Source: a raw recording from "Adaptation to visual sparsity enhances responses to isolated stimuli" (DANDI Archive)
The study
The authors image genetically targeted neurons of the motion-vision pathways in the optic lobe of living, head-fixed Drosophila by two-photon microscopy while the fly views light and dark patterns. They ask how these neurons adapt to stimulus sparsity, that is, whether contrast changes are rare and isolated or dense.

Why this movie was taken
It is one of many recordings across cell types and flies, not chosen for what it shows. L1 lamina neurons, an input to the ON (brightening) pathway, express GCaMP6f (brighter = more calcium; file genotype +;UASGC6f_L1(5a);+) in a 2-7-day-old female. One plane, excitation 930 nm. Top: fluorescence. Bottom: difference from each pixel's clip median (grey none, white brighter, black dimmer). First minute (0-59.69 s, 195 frames) of a 15 min recording; 4 raw frames averaged per frame, about 0.31 s each, using the stated 13 frames/s (the file also carries a conflicting rate of 3). Background subtracted, smoothed, enlarged 2x, fixed contrast; no bleaching correction. Stimulus identity and times, scale and orientation are not recorded. Speckle is photon noise; paired black and white edges may be tissue motion, faint stripes stray stimulus light. No structures are labelled.

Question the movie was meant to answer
Does calcium in L1 neurons change during the visual stimulation experiment, and if so where and when?

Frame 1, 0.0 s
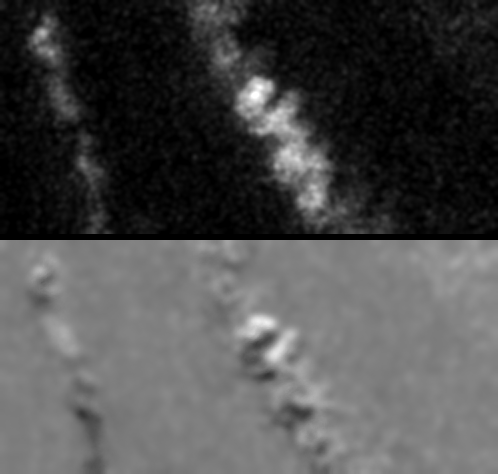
L1 neurons are first-order visual interneurons, one per column of the eye's map. From other work, photoreceptors R1-R6 release histamine onto them in the lamina, opening chloride channels, so brightening hyperpolarises L1 and darkening depolarises it. L1 axons run into the medulla and form terminals in layers M1 and M5. There they release glutamate onto ON-pathway cells such as Mi1 and Tm3, where glutamate-gated chloride channels, together with GABA receptors, restore the sign [PMC6845231]. Calcium at an L1 terminal should therefore fall with light and rise with dark, and GCaMP6f should follow with some lag. The recording can test whether that happens here, and in which columns.

The L1 arbors form two roughly parallel bands, one bright and knobby, the other thin and dim. These are probably the two medullary terminal layers, with the knobs as swellings of neighbouring columns, though nothing is labelled. Their resting fluorescence reflects indicator level and focus as well as calcium, so the brighter band need not be the more active. Relative to the clip median, the knobs show closely paired light and dark edges, which fits tissue sitting slightly displaced better than a calcium change. The paler middle and darker end of the thin band are equally ambiguous, so no response can yet be assigned.

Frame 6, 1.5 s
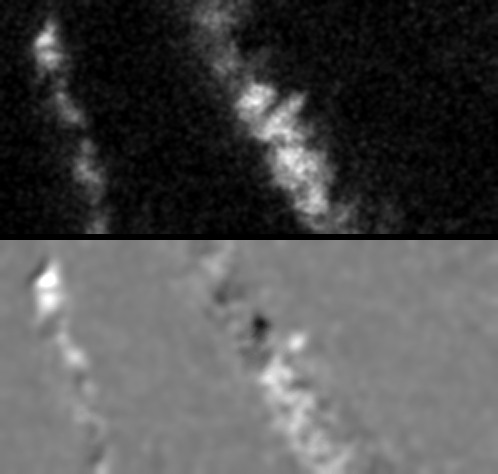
L1 calcium probably rises along the whole thin band, as expected if these columns have just gone dark or are recovering from light. The band climbs from near its median at 0 s to about 35% above it by 0.9 s and then holds. Its end swelling leads and ends highest, roughly 50% above. The fine background speckle suggests that little stimulus light is reaching the detector, which would fit depolarised L1 cells with open voltage-gated calcium channels. The start of scanning could also contribute, because nothing before 0 s is seen.

The thick band gains less, about 10% overall, and its terminals diverge. The large knob is above its median until about 0.9 s, then falls just below it by 1.5 s, while the terminals below it keep brightening. The knob's shape changes as it dims, so a tilt of the tissue probably explains the divergence better than neighbouring columns seeing opposite contrasts.

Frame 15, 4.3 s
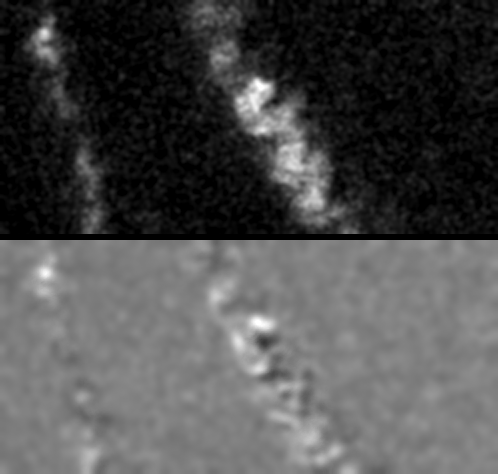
L1 calcium stays high along the thin band for about 3 s, then falls abruptly at 4.3 s, probably because the fly's visual field brightens. The band sits 32 to 48% above its median through 4.0 s, then drops to 14% within one frame. The background speckle coarsens at 4.0 to 4.3 s, as stray stimulus light would make it. Light would hyperpolarise L1, close its calcium channels and let pumps clear the terminals. The thick band falls too, from about 14 to 8% above median, so both terminal layers probably share the change. L1 in two other flies drops at the same moment and the ON cell Tm3 in another fly rises, which a focus change in one brain could not arrange.

Before that, the large knob recovers from its dip and is mostly above median by 3.4 s, while its lower neighbours peak near 2.5 s. The knob's outline changes as it recovers, so this exchange probably reflects tissue settling more than opposite signals in neighbouring columns.

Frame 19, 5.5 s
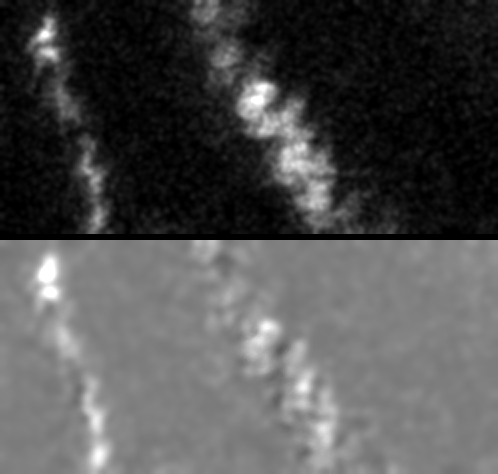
L1 terminals in both bands now gain calcium together, probably as a brief light period ends. The thin band stays low from 4.3 to 4.9 s, only 14 to 29% above its median, while the background speckle is coarse. At 5.2 s the speckle becomes fine again and the whole band jumps to 66% above median within one frame, staying there at 5.5 s. The thick band rises less, from about 6 to 13%, and less evenly, because its knobs still carry patches from small shifts.

The timing fits darkening: histamine release from photoreceptors falls, L1 depolarises and calcium channels open at both levels of each axon. Displacement is slight here and would change the thin band's signal by only a few per cent, so neither a slide nor a lone flicker explains the gain. The larger response in the thin band need not mean stronger calcium entry, since its resting signal is lower.

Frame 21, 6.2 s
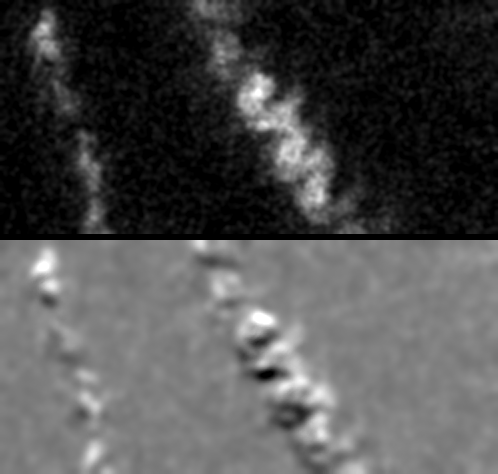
L1 calcium begins to fall while the fly's brain slides, so two separate events overlap here. The thin band eases from 64% above its median at 5.5 s to 54% at 5.8 s, then halves to 27% at 6.2 s as coarse background speckle returns. That timing matches renewed light hyperpolarising L1. The earlier easing, while the speckle is still fine, probably reflects decay of the response to darkening.

From 5.8 s both bands also move together, roughly lengthwise toward the thin band's end swelling. The large knob and its neighbours gain bright leading edges and dark trailing edges that deepen by 6.2 s. Calcium entering separate columns has no reason to produce edges all facing one way, whereas tissue pulled by muscle or pulsing haemolymph would; which of these acted is not visible. A slide of this size barely changes the thin band's total signal, so it masks local detail in the knobs but does not account for the fall along the whole band.

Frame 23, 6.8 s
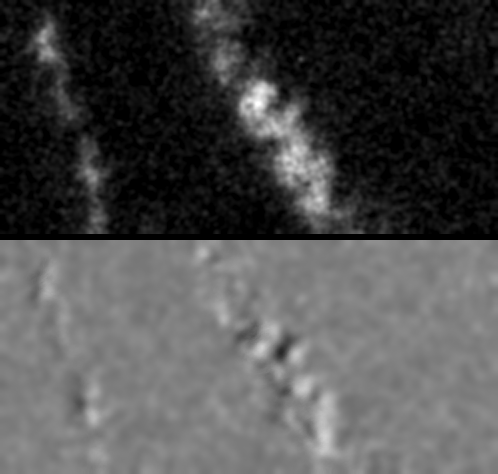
L1 calcium reaches a low point as the fly's optic lobe settles back. The thin band is only about 10% above its median at 6.5 and 6.8 s, after 54% at 5.8 s, and the background speckle stays coarse throughout. Light still falling on these columns would hold L1 hyperpolarised and keep its terminals low. The thick band falls in step, to about 4% above median. Returning to its place does not restore the thin band's signal, so displacement was not what had dimmed it.

The tissue is still displaced at 6.5 s, when the large knob keeps its bright leading cap and dark trailing edge. Most of this pattern is gone by 6.8 s, when the knobs have slid back along the band. A displacement that reverses within about a second, with both bands moving together, supports brief tissue movement, probably muscular with elastic recoil, though the cause is not visible. The small light and dark pairs that remain fit a slight sideways offset.

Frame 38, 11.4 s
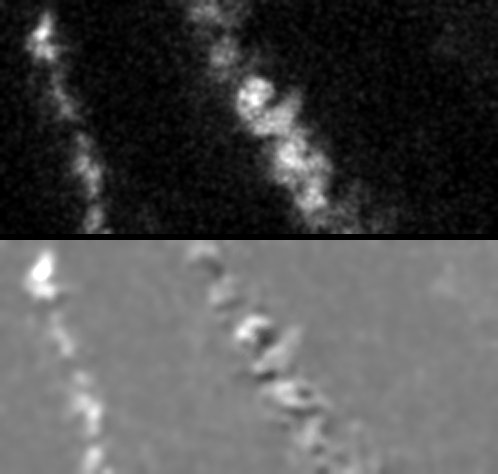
L1 calcium now cycles regularly, rising and falling together in both terminal layers about every 2 s. The thin band peaks roughly 60% above its median at 7.4, 9.5 and 11.4 s and sinks to about the median at 8.6 to 8.9 s and 10.5 to 11.1 s. The thick band follows in phase with smaller swings, about 17 and 14% above median at the first two peaks and near zero between them. Each low coincides with coarse background speckle and each high with fine speckle. If that speckle is leaking stimulus light, the fly is probably seeing light and dark alternate, each for about 1 s. Darkness would depolarise L1 and open its calcium channels, and light would reverse this.

Within each dark phase the signal peaks early and declines before the light returns, as a contrast response that partly adapts would. Displacement at 9.8 and 11.4 s makes local patterns in the knobs unreliable, but the tissue does not move with this rhythm, so movement does not explain it.

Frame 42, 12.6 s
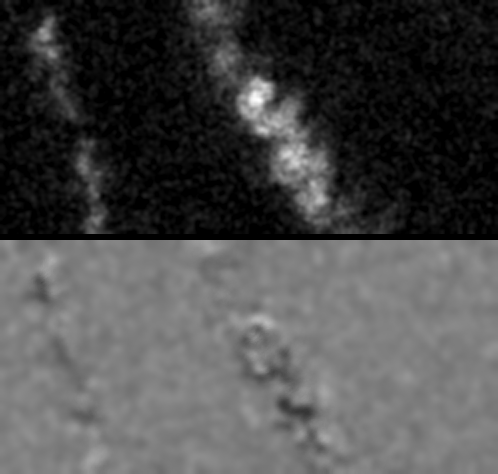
L1 calcium probably falls across the visible columns, ending the raised phase seen at 11.4 s. The thin band stays bright through 11.7 s, weakens slightly by 12.0 s, drops steeply by 12.3 s and sits at or just below its median at 12.6 s. Movement along the band explains this poorly, because the arbors are displaced in much the same direction at 11.4 and 12.3 s yet the thin band is far dimmer the second time, and it stays dim once they return. A focus change remains possible.

The steep drop coincides with coarser background speckle at 12.3 and 12.6 s, the same pairing as before. If that is leaking stimulus light, brightening would hyperpolarise L1, close calcium channels and let pumps clear the terminals. The slight earlier weakening may be decay of the dark response.

The thick band's knobs are already near median at 12.0 s, before the thin band falls, but their fluctuations are too entangled with displacement to establish different kinetics in the two layers.

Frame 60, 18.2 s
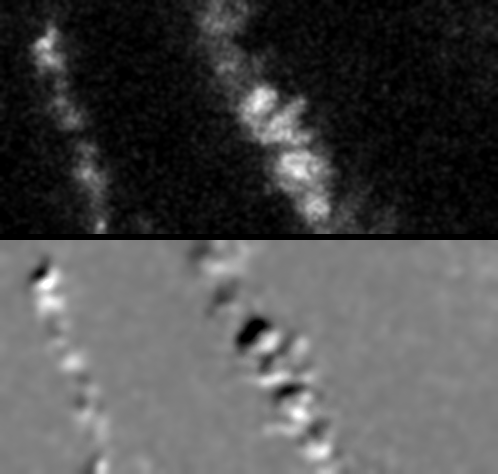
L1 calcium rises and falls through two more full rounds and then rises again, keeping the 2 s rhythm. The thin band is raised to about half above its median at 13.5, 15.4 to 15.7 and 17.5 s, and falls to or below the median at 12.6 to 12.9, 14.5 to 15.1 and 16.6 to 16.9 s. The thick band swings less: slightly raised at 13.5 s, dimmed along its core at 14.5 s, up about 9% at 15.7 s. Lows again coincide with coarse background speckle and highs with fine speckle, as expected if alternating light and dark hyperpolarise and depolarise L1. Highs and lows sink slightly together from cycle to cycle, so the size of each swing hardly changes. This looks more like a falling baseline than a response that adapts away.

By 18.2 s the tissue has shifted strongly along the bands, from the large knob toward its lower neighbours. The thin band had already brightened at 17.5 s, with less displacement, so this gain is probably real calcium.

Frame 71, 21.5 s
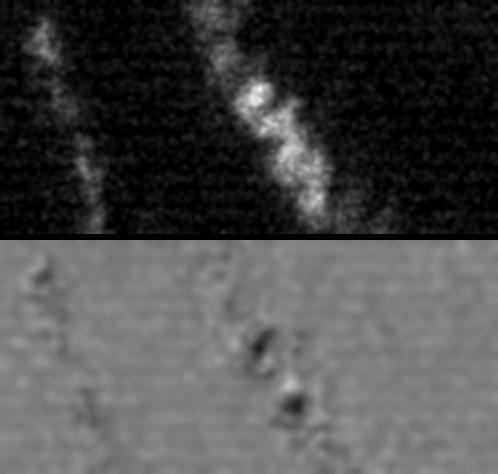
L1 calcium stays raised for over 3 s in what is probably a long dark period, then falls as stray stimulus light appears. After its peak at 17.5 s, the thin band holds 25 to 33% above median from 18.5 to 20.9 s, while the background speckle remains fine. From other work, L1 calcium has a transient component that reports contrast and a sustained one that grows in dimmer light [PMC8967382]; a peak settling to a plateau fits both. The brain is displaced along the bands through 19.4 s and recoils over about 1.5 s, perhaps after a muscle pull. The plateau outlasts this, so displacement does not create it, though the uneven pattern in the knobs near 19 s is unreliable.

At 21.5 s the thin band drops within one frame to about 9% below its median, with little sideways shift. Two thick-band terminals, the large knob and a lower neighbour, darken mainly in their cores. Faint stripes cross the background at that moment, which fits brightening that hyperpolarises L1 and shuts off calcium entry.

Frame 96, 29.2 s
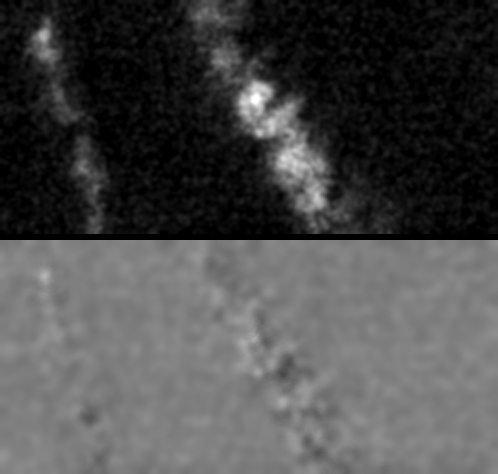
L1 calcium is low and steady in constant stray light, broken by one brief wave that crosses the columns near 27 s. The thin band stays within about 10% of its median through 26.8 s, then rises along its whole length at 27.1 s, by about half on average and three quarters at its end swelling. At 27.4 s the end swelling is already fading while the rest holds, and by 27.7 s the gain is gone. The thick band's terminals brighten together by about 11% at 27.7 s, just after the thin band, and tissue in a distant corner brightens at 28.0 to 28.6 s.

Such an order fits a dark edge or bar crossing the visual field and depolarising one column after another, since L1 terminals map visual space. The background stripes persist, so this is probably a local darkening and not a whole-field one. The bands show little displacement at 27.1 s, so movement explains the wave poorly.

The thick band's displacement at 22.8 s, by contrast, is tissue movement, mostly resettled by 24.0 s.

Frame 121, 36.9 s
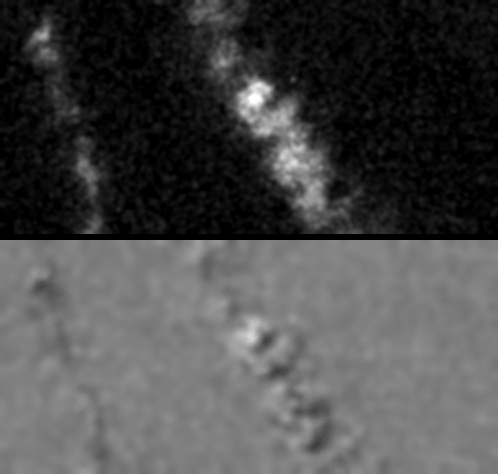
The fly's brain moves back and forth here, and L1 calcium shows no response, only a slow decline in the thin band. By 30.5 s the large knob gains a bright cap at its outer end, away from its lower neighbours, with a dark trailing side. By 31.7 s the edges reverse as the tissue slides the other way. The offset shrinks by 33.2 s, swings back by 34.5 s and nearly disappears at 35.7 s. The thin band's end swelling largely reverses with the knob, as expected if the whole neuropil is pulled, perhaps by muscle.

Despite this movement the thin band's total signal stays near its median until about 33 s, then sags about 10% below it, while the thick band hardly changes. L1 may be settling to a lower calcium level in prolonged light, though a slow focus drift could do the same. Background speckle and stripes remain at one level, so stray light is probably steady and no new fall in L1 calcium would be expected from it.

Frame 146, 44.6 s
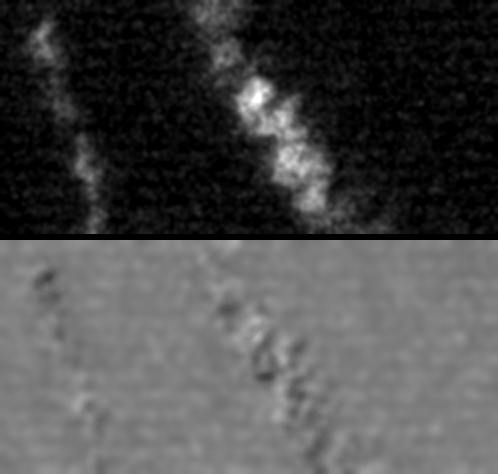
A second brief wave crosses the L1 columns near 39 to 40 s, and then calcium returns to its steady level in the light. The lowest thick-band terminals brighten first at 39.1 s, the large knob and its neighbours at 39.4 s. The thin band is still about 11% below its median then, but rises along its whole length by half at 39.7 s. At 40.0 s only its end swelling stays bright, about 75% above median, and by 40.3 s that too has faded. Tissue in a distant corner brightens from 39.1 to 40.0 s.

The signal travels along each band toward its upper end, thick band before thin, as when a dark edge or bar crosses neighbouring columns in turn and depolarises each for a fraction of a second. Displacement is small, and a tilt through focus would not be expected to light the columns in sequence and then restore them.

Afterward both bands stay within about 10% of median through 44.6 s under steady stripes. The end swelling is a little low, perhaps because L1 stays hyperpolarised in the light.

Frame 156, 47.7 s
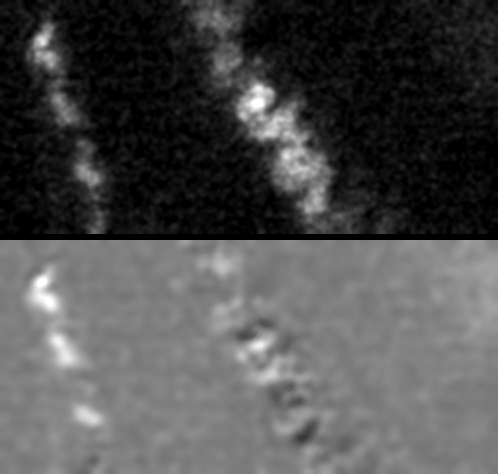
L1 terminals brighten in a travelling wave that begins at 47.4 s, probably as a dark edge or bar passes over their columns. Until 47.1 s the thin band stays about 10% below its median, as expected for L1 held hyperpolarised by steady light. At 47.4 s the thick band's terminals rise together by about 10% and the thin band lights only at the part farthest from its end swelling. By 47.7 s the middle of the thin band is about 90% above median and the end swelling about 50%, while the farthest part is already fading and the thick band is nearly back.

The three bright swellings at 47.7 s are probably column terminals, each depolarised as the stimulus reaches its point in visual space. The one-sided edges in the large knob are a small slide along the band and hide local detail. Haze also brightens in the distant corner; it may be out-of-focus L1 tissue joining the wave, but a slight movement in depth could add to it.

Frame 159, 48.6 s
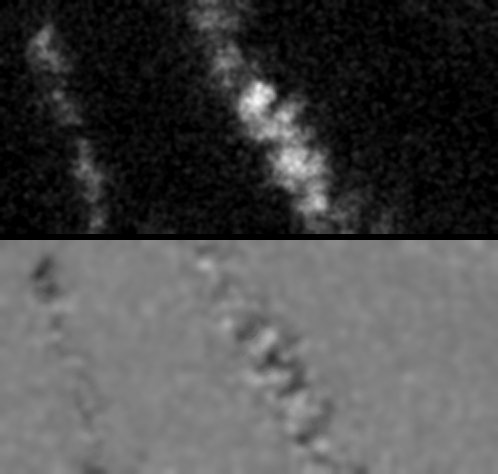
The wave leaves the thin band through its end swelling, and each L1 column returns to its resting level within about 0.6 s. At 48.0 s the end swelling peaks about 75% above median, while the middle has mostly faded and the farthest part is slightly below median. By 48.3 s the end swelling is about 9% below median, and by 48.6 s about 18% below. The peak therefore moves along the row of columns in order, as a dark edge or bar crossing the visual field would make it.

The end swelling's collapse within one frame is steep for GCaMP6f but matches the drops already seen when stray light returned, so renewed light probably hyperpolarises L1 and stops calcium entry at once. The distant haze outlasts the thin band slightly, gone by 48.6 s, which fits its tissue viewing a later place on the path, though a small depth movement cannot be excluded.

The thick band shows only slight dimming and shifting paired edges, because its rise came earlier.

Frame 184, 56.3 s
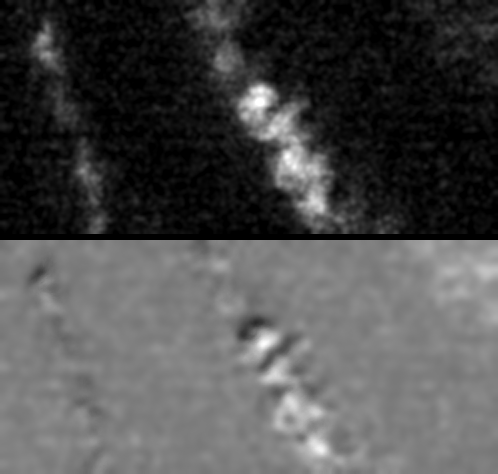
L1 calcium stays low for several seconds and then a large wave crosses the columns in the opposite order to the last one. The thin band sits about 10 to 15% below its median from 48.6 to 53 s, as expected for L1 in steady light. At 55.7 s it rises along most of its length, by about 60% on average, with the end swelling nearly doubling. By 56.0 s the end swelling has almost faded while the far part is still rising, and by 56.3 s the band is back below median. The thick band follows, its large knob at 56.0 s and its lowest terminals at 56.3 s, with the distant corner brightening at the same time.

A dark edge or bar moving the other way through visual space would depolarise the columns in this reversed order.

The brain also slides repeatedly: the large knob darkens at its outer edge at 49.8, 52.3 and 56.3 s, probably with muscle pulls. This distorts the knobs' edges but cannot account for the thin band's doubling.

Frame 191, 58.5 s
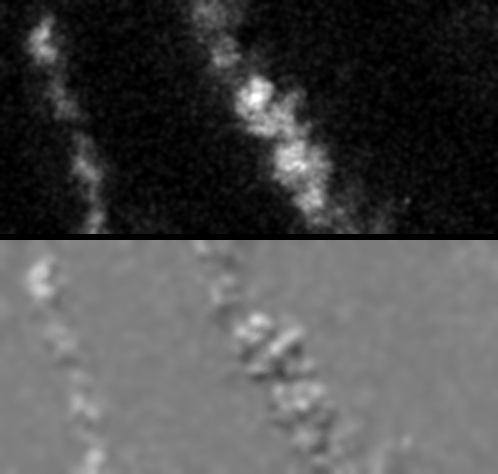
L1 calcium rises across both layers as the stray light fades, probably because the whole visual field darkens. The thin band stays about 5% below its median through 57.5 s, starts to rise at 57.8 s and is about a third above median along its whole length at 58.2 s. The thick band's terminals gain about 5% at 58.2 s, with few one-way edges. Background stripes and coarse speckle give way to fine speckle over the same frames. Loss of light would reduce histamine release and depolarise many L1 cells at once.

All parts of the thin band rise together here, unlike an edge or bar passing from one column to the next, so a field-wide change is more likely than a local one. L1 in two other flies rises at the same moment, which argues against refocusing of this brain. By 58.5 s the signal has begun to decline, and the large knob is bright at its outer end, which suggests the tissue has slid that way, so its local pattern is unreliable.

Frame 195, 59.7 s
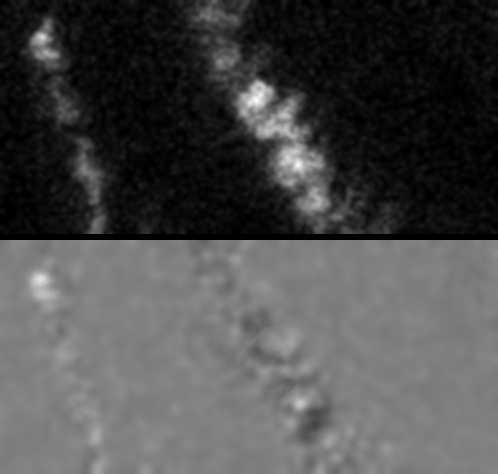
L1 calcium declines from its peak at 58.2 s but stays raised in the thin band while darkness probably continues. The thin band goes from 24% above median at 58.5 s to 11 to 19% at 59.4 to 59.7 s, and its end swelling remains bright apart from a dip at 59.4 s. The background speckle stays fine, so this looks like a transient response to darkening settling toward a sustained level. The thick band is already back near median, and patches left in its knobs are probably residual offset.

Over this minute, L1 calcium does change, and clearly so. It is high in probable darkness and low in probable light, cycling about every 2 s from 4 to 17.5 s, held up until 21.2 s, low afterward, and high again from 58.2 s. Four brief waves cross the columns near 27, 40, 48 and 56 s. L1 in other flies shows the same sequence at nearly the same times, so a visual origin is very likely, although the stimulus itself is not recorded here.

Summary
L1 neurons carry photoreceptor contrast signals from the lamina to the medulla. From other work, light makes photoreceptors release histamine, which hyperpolarises L1, so terminal calcium falls with brightening and rises with darkening [PMC6845231, PMC8967382]. The two L1 bands are probably the M1 and M5 terminal layers, although neither is labelled. L1 calcium was raised until 4.0 s, then rose and fell together in both bands about every 2 s, with thin-band peaks at 5.2, 7.4, 9.5, 11.4, 13.5, 15.7 and 17.5 s. It stayed raised until 21.2 s, dropped at 21.5 s and remained low until the thin band rose by about a third at 58.2 s. High signal coincided with little stray light and low signal with more of it. In between, four brief waves crossed the columns near 27, 40, 48 and 56 s, raising the thin band by about 50 to 60%. Meanwhile the brain repeatedly slid along the bands and recoiled, notably near 6, 18 to 19, 30 to 37 and 52 s.

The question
Yes. L1 calcium changes during the recording, in both layers but most strongly in the thin band, which averaged about 49% above its median in the dark phases of the 2 s cycle and 8% in the light phases, against 8% and 2% in the thick band. These swings run in antiphase with stray light, recur at the same times in L1 of two other flies, and are opposed in the ON cell Tm3 of a third, so they are very probably visual. Sideways movement would change the thin band by only a few per cent. The waves are column-specific: near 40 and 48 s the signal moved along the thin band toward its end swelling, and near 56 s away from it, with thick-band terminals lighting before or after according to the wave. That fits dark edges or bars crossing visual space in different directions. The stimulus is inferred from stray light and from other flies, not recorded, so its identity and exact timing remain unknown.

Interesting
1. The thin band changed much more, relative to its resting signal, than the thick band, and the dimmer band also did so in two other flies. L1 may regulate calcium differently in its two layers, for example through channel density or local feedback. Moderate confidence in the difference, low in its cause, because a brighter baseline or out-of-focus light would also shrink the thick band's relative change. Co-expressing a calcium-insensitive red marker and imaging both layers with timed flashes would test it.

2. During rapid cycling, peaks fell from about 66 to 48% while lows fell by a similar amount, so the swing kept its size and L1 showed little adaptation to repeated flashes. Isolated waves after many seconds of steady light were as large, and the end swelling nearly doubled at 55.7 s. L1 may therefore respond at least as strongly to rare, local darkening as to frequent, widespread darkening. Low confidence, because the stimuli differ in area and contrast. Showing the same edge after sparse and dense histories would test it.

3. The brain was pulled repeatedly along the same axis, sometimes for over a second, then recoiled. I am confident of the movement, but a muscular cause is a guess. Behavioural state might also alter L1 calcium. Filming the legs and proboscis while imaging volumes with a red marker would test both, and silencing candidate muscles would identify the source.

